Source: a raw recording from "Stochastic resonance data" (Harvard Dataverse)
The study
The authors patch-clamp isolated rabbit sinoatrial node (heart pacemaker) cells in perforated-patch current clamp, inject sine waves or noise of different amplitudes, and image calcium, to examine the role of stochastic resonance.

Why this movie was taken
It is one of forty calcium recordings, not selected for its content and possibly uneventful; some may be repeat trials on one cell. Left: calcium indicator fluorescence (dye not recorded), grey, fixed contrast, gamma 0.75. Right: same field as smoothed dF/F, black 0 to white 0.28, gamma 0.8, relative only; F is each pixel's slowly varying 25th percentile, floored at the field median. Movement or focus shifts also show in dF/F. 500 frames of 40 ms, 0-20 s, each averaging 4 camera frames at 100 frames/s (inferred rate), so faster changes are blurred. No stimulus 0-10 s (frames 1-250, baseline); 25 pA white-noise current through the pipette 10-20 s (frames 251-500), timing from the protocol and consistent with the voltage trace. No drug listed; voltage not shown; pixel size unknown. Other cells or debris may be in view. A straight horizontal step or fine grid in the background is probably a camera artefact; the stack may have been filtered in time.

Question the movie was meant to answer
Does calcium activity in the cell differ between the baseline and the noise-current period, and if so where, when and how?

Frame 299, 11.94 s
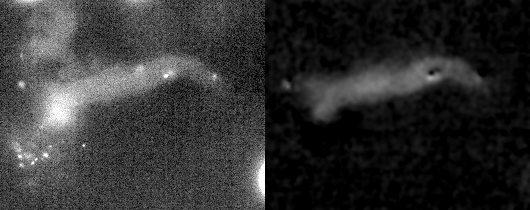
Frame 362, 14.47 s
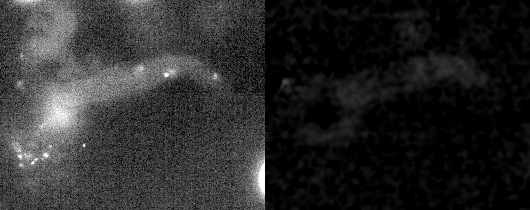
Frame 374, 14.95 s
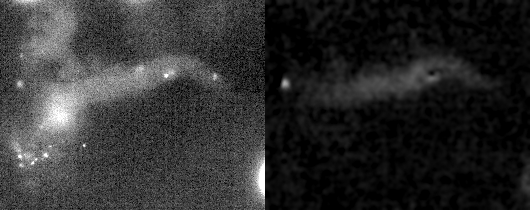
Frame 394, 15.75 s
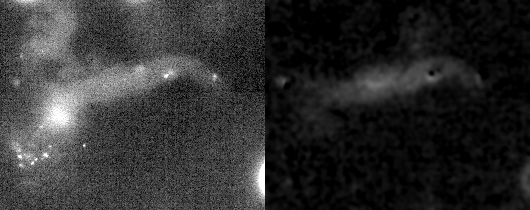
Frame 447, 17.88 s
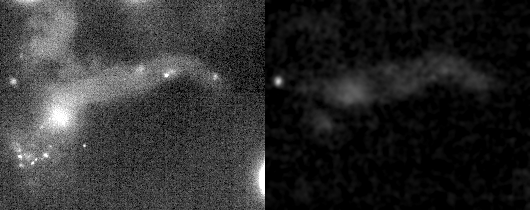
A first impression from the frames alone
Weak whole-cell calcium rises without beats, larger and more frequent during noise. Seen: rises spanning the spindle at about a fifth to a quarter of beat size peak at 11.30, 13.15, 13.55, 14.07, 16.55, 17.27, 18.88 and 19.88 s. They come and go within about 0.3 s, stay inside the cell, and the arm organelle makes no beat-like move. Baseline has only smaller ones (near 2.0, 5.1-5.35 and 8.38 s). Inference: noise may depolarize the whole membrane enough to open some L-type channels without triggering full release. Synchronized local releases left unused in long pauses could give the same signal. If real, subthreshold noise changes calcium handling without changing the rate.

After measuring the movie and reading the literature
Noise current synchronizes weak calcium rises between heartbeats
In one slow-beating heart pacemaker cell, a weak random current did not speed up beating but enlarged the small calcium fluctuations between beats and made them cell-wide, and many of them came at the same moments as in another recorded cell given random current.

What is missing comes first. The voltage trace and channel blockers were not available, so voltage and L-type entry remain inferred.

Recording 594 is a slow, irregular pacemaker cell: eight beats in the ten baseline seconds, seven during 25 pA noise. Noise did not raise its rate, but calcium between beats changed.

All eight named rises are present, at 0.20-0.26 of a beat. Baseline pauses contain smaller ones, up to 0.17, some local (frame 119). Large rises number one against eight, or one against four when matched for time since the last beat. With a low threshold the rate differs little, so 'more frequent' holds mainly for large rises.

The shared variance of twelve segments rises 3.4-fold while local variance is unchanged. Size and distant correlation differ between epochs in all 24 processing variants tried (p 0.008-0.048, nine pauses). Deeper troughs are less secure (p up to 0.079), and the matched maximum alone reached only p=0.064.

Two of two other recordings with long quiet time show larger fluctuations during noise: clear in 588, weak and outlasting the noise in 573. Among three fast cells, 603 has one noise-only sub-beat rise; 637 and 638 have none.

A stronger test of cause came from comparing recordings. If one noise waveform was replayed, responses should coincide. Between beats, 594 matches 588 at zero lag during noise (r=0.49, no circular shift as high) but not clearly at baseline (r=0.15). Six of eight rises coincide with a 588 peak, five of eight without 588's beat (p=0.021). 588 and 573 also match (r=0.44). Against this: 594 matches 573 only weakly, 603 and 638 not at all, the first four noise seconds are not significant, two rises have no partner, and the comparison was made after seeing the traces. Replay of one waveform is inferred, not documented in what I read.

Could processing create it? The 40 ms averaging blurs spread, so simultaneity is known only to about a frame. Display contrast and drift correction did not matter. Scattered light reaches the 594 background, which also follows 588; removing off-cell signals lowers the match to r=0.37 or, on a stricter cut, 0.28 (p=0.017). It weakens but survives.

The paper (PMC13174630) reports enlarged, coupled subthreshold voltage and calcium fluctuations and larger releases in dormant cells. What is left is the same response between beats of one firing cell, and its shared timing. Local hot spots in some rises suggest store release contributes, so 'entry without release' is not established. The deposited voltage traces would settle most of this.

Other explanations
1. Longer pauses give spontaneous local releases more time to synchronize: about 7%. Against: SD and distant correlation survive matching, local residual unchanged, coincidence with 588. For: only nine pauses.
2. Small aborted action potentials rather than passive subthreshold swings: about 25%, overlapping the best explanation. For: one beat is only 0.56 dF/F at 10.74 s. Needs voltage.
3. Travelling calcium waves: <5%. 14.07, 18.88, 19.88 s are simultaneous within a frame; others have mixed lags to about 50 ms, and 40 ms frames hide fast spread.
4. Optical or camera artefact shared by recordings: about 4%. For: 594 background also correlates with 588. Against: neighbour and right-hand areas do not, 588's own background does not follow either cell, and off-cell amplitude is about 12% of the cell's, consistent with scattered light.
5. Chance in one recording: about 4%.

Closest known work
PMC13174630 (opened, large parts): nearest; same dataset and effect in dormant cells. Left as new: the same between beats of one slow-firing cell (594), no rate gain there, and timing shared with another recording. PMC8063038 (opened, passages): cAMP in dormant guinea-pig cells gives joint whole-cell calcium and voltage oscillations; drug, no injected noise. PMC8997967 (opened, passages): Cav1.3 supports synchronized local release in mouse cells under adrenergic drive; a plausible route only. PMC3695077 (not opened, abstract only): variable local release timing and beat variability.

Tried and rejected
Plain cross-correlation with beats included: 594 vs 588 in noise only r=0.20, p=0.115; 10 recording pairs screened, only 588 vs 573 clear. Masking the beats revealed 594 vs 588. All 16 smaller and larger noise rises: 8 match 588, chance 4.3, p=0.025. Lag maps too noisy to fix an onset site. First 588 background mask was empty, redone. Recording 637 gives no usable diastole.

